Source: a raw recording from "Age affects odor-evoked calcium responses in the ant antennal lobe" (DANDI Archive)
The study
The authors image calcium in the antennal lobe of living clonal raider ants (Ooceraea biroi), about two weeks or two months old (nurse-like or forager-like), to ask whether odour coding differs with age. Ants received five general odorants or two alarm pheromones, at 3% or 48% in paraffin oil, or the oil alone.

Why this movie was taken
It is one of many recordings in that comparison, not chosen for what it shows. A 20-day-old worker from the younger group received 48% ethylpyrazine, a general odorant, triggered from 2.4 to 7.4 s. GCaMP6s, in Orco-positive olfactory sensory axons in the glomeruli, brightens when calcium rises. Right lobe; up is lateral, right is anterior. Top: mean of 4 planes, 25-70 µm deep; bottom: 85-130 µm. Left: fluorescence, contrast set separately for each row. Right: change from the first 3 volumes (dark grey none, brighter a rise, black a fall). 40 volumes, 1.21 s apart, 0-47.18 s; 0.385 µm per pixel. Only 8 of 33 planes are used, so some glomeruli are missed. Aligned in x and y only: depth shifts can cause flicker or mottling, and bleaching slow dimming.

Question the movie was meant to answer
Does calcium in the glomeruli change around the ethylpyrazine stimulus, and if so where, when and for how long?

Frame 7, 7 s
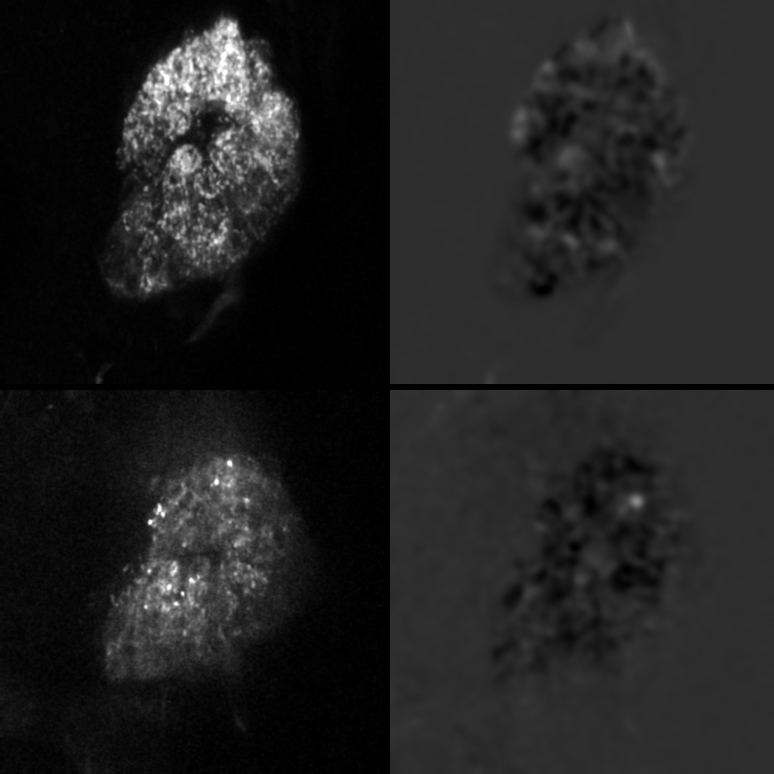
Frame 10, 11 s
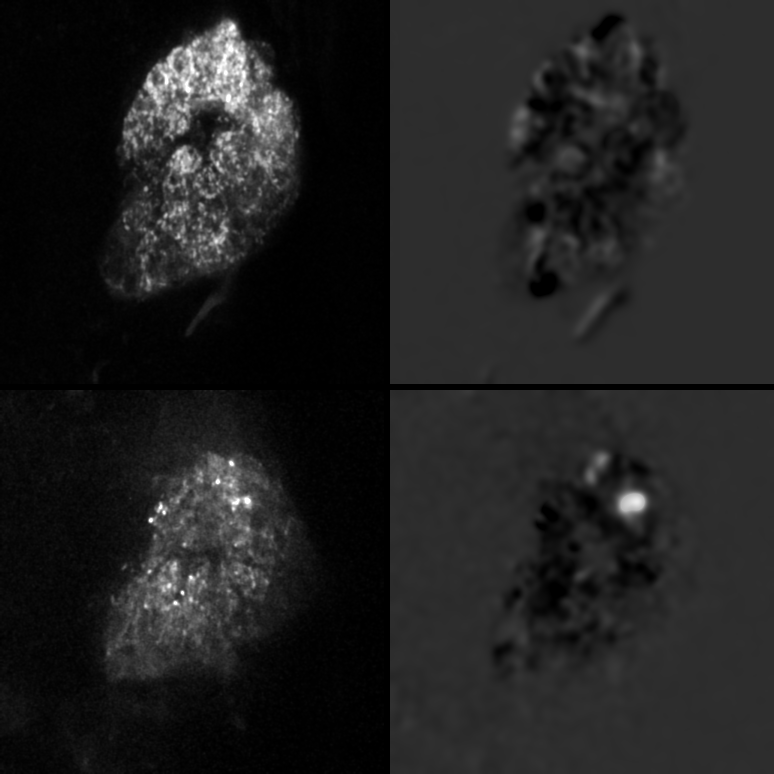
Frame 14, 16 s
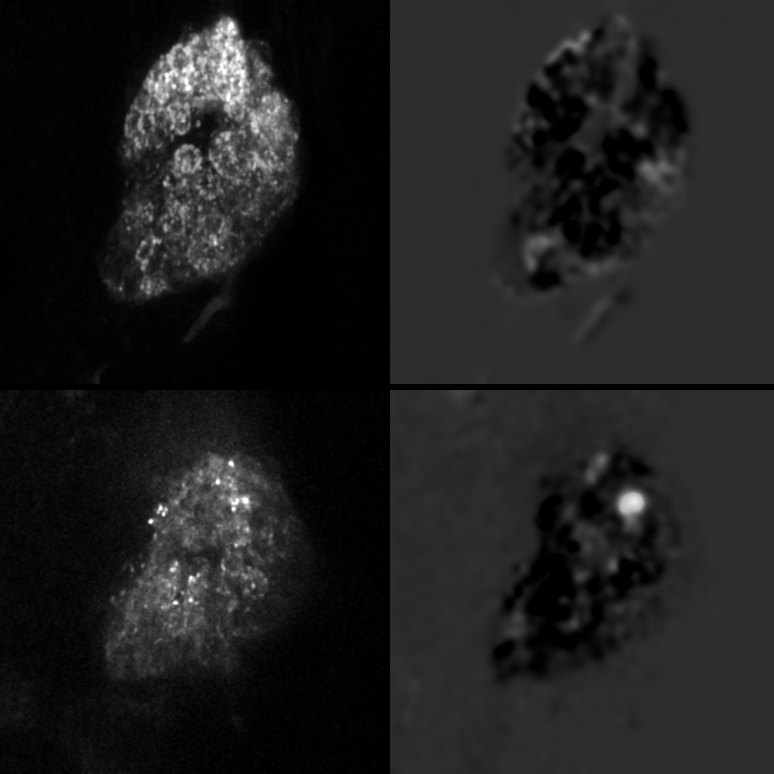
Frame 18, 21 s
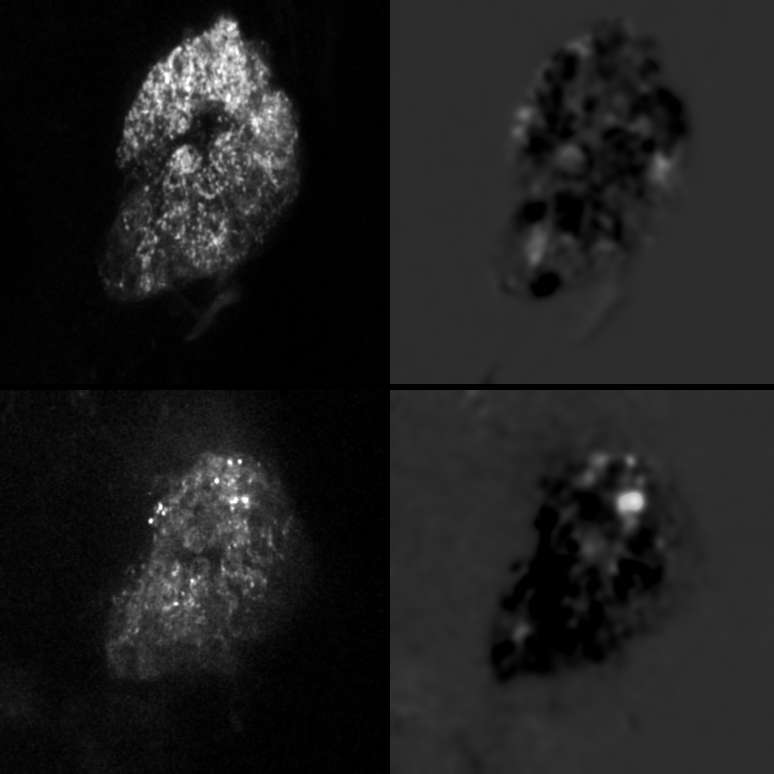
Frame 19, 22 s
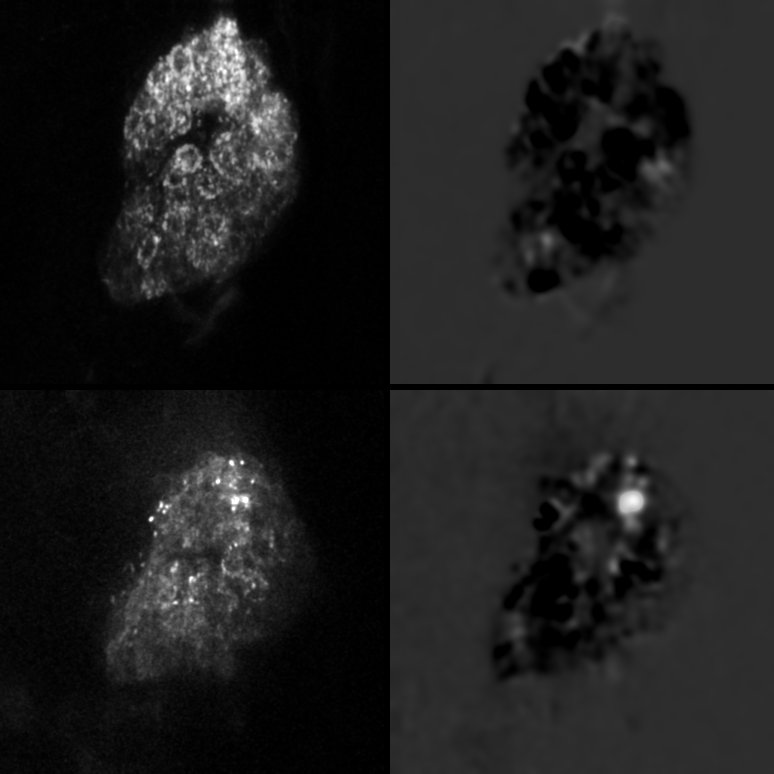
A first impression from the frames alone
Sensory-axon calcium in one glomerulus (or part of one) stays high for almost 40 s after a 5 s ethylpyrazine pulse. Seen: the site emerges at 5-6 s, is clear at 7 s, reaches about 2.8 times rest by 11-12 s and is still about 2.5 times rest at 47 s, through repeated changes of sampled depth. Known: GCaMP6s decay is far shorter than this. Inference: something still drives the axons or keeps terminal calcium up, such as lingering odour, a receptor-odorant pair that shuts off slowly, or slow presynaptic calcium clearance. The recording ends before recovery, so the duration is only a minimum.

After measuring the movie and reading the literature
One smell-input site stays lit after odour
In one recording of one young ant, a tiny deep spot in the smell centre began to brighten near the end of a 5-second puff of ethylpyrazine and was still more than twice its resting brightness about 40 seconds later, but in the only other recording of the same odour in that ant it faded much further.

In 1 of 2 ethylpyrazine recordings of one 20-day-old clonal raider ant, a small group of sensory-axon profiles deep in the anterior-lateral antennal lobe stays bright for about 40 s after the pulse. In the other, the same region responds but fades to about 30% of its peak change. What would show the cause, an odour detector at the antenna or a calcium-insensitive marker, is not in these data.

The first reader's observation is right. A 3 µm disc starts to climb at 6 s, reaches three times rest by 11 s and is 2.8 times rest at 47 s. Some pixels are clipped, but the unclipped change panel gives the same result: about +205 to +230% at plateau and +170% at the end. Only this one of 11 responding points in the movie never halves.

The onset is not a change of focus. Surroundings match baseline at 0.94-0.96 while the site rises, and neighbouring static puncta hold steady. The same region does not respond to 4-methyl-3-heptanol. The late level is less secure. Each panel averages four planes, sampled depth drifts, and an unrelated punctum steps up at frame 16 and stays. The site does not follow the depth match, so I judge most of the plateau real, without proof. The signal sits in two or three puncta about 2 µm across, so "one glomerulus" is an inference.

Delivery is a serious candidate. Ethylpyrazine responses in this ant reach half-maximum at about frames 9-10, after the valve closes, against frame 6 for isopropanol in another ant. That suggests slow arrival and clearance, although the ants differ. A superficial anterior glomerulus decays slowly in 2 of 4 ethylpyrazine movies and returns towards rest in the other 2. Weaker sites here recover by about 35 s, so lingering odour would have to be held only by the most sensitive axons. The repeat also recruited almost the whole deep lobe, so the two nominally identical stimuli were not equivalent, for unknown reasons. Two other ants showed no comparable deep site, with unmatched planes.

The source paper, in the parts read, does not mention this; it notes slow decline only for 3-hexanone in old ants. The nearest known result opened is in flies, where strong pulses give sensory firing that outlasts the odour and the authors leave lingering odour versus intracellular persistence open. What remains new is a longer single-ant example of a known kind. Repeated pulses with an odour detector, in single planes and over minutes, would decide the cause.

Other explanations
1. Slow shut-off of a receptor-odorant pair in clean air (about 12%). For: 1 of 11 points outlasts the rest. Against: 1 of 1 same-ant repeat faded to about 30%.
2. Slow presynaptic calcium clearance, or calcium-loaded or damaged varicosities (about 10%). For: signal concentrated in 2-3 puncta. Against: at rest before this pulse and responsive in another trial; order unknown.
3. Real onset, late plateau propped up by depth drift or by averaging 4 planes (about 15%). For: local match falls to 0.82-0.89; an unrelated punctum steps up and stays. Against: already about 3x at frames 10-12 with local match 0.93-0.94; no correlation with depth match later; nearby static puncta steady to within about 15%.
4. Wholly a depth, averaging or display artefact (about 3%). Against: graded timing, repeat of the response, absence with the other odour, unclipped panel agrees.

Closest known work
Nearest opened paper: PMC4994068 (passages read). Drosophila sensory neurons keep firing after strong ethyl butyrate pulses, GABA receptors sharpen it at the terminals, and the authors leave lingering odour versus intracellular cascades open. Same kind of effect and same ambiguity; differs in species, odour, mainly voltage readout and seconds rather than tens of seconds. Left as new: only a longer example, in one ant, to ethylpyrazine.
PMC5960692 (passages read): Drosophila sensory-axon calcium has prolonged classes depending on odour and glomerulus; in most glomeruli positive responses reached baseline within a 20 s recording. Same readout level, shorter.
PMC6581506 (passages read): Drosophila sensory-axon calcium is sustained over long stimulation; a caption on another measure notes slow activity outlasting the stimulus at some doses.
PMC11265976 (passages read): same dataset; slow decline only for 3-hexanone in PGb of old ants.
PMC3499765 (keyword passage only): receptor-dependent dynamics; nothing found on tens of seconds.
PMC13733831 (opened; short text only, no match). PMC2841603 (not opened).
From memory only, untested: supersustained fly responses and ultra-prolonged mosquito CO2-neuron activation.

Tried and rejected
- Depth shift as cause of onset: rejected. As contributor to the late level: not excluded.
- Clipping as cause of persistence: rejected by decoding the unclipped dF/F panel.
- Static granule: no bright punctum at the site in the baseline here or in the 4-methyl-3-heptanol trial.
- Measure unable to see recovery: rejected; median half-times are 16 s (this movie), 23 s (repeat), 14 s (isopropanol).
- Projection: each panel is a mean of 4 planes 15 µm apart, so a shift could swap structures in and out, and a single plane could not be inspected. This is a live limit on the plateau, not on the timed onset.
- Site matching between same-ant trials: anatomy gives an offset of (11-12, -12 to -13), change maps (9-10, -17 to -18), both r about 0.77. Same region within about 2 µm; identity of single puncta unproven.
- Threshold-based onset frames were unreliable for the small samples other2 (9 points) and other3 (2 points), and were not used.
- Other points that never halve (2 in other6, 1 each in other4 and other2, 3 in other5) show that the half-decay criterion alone is not specific; several rise late or lie at the lobe edge, and I did not trace each.

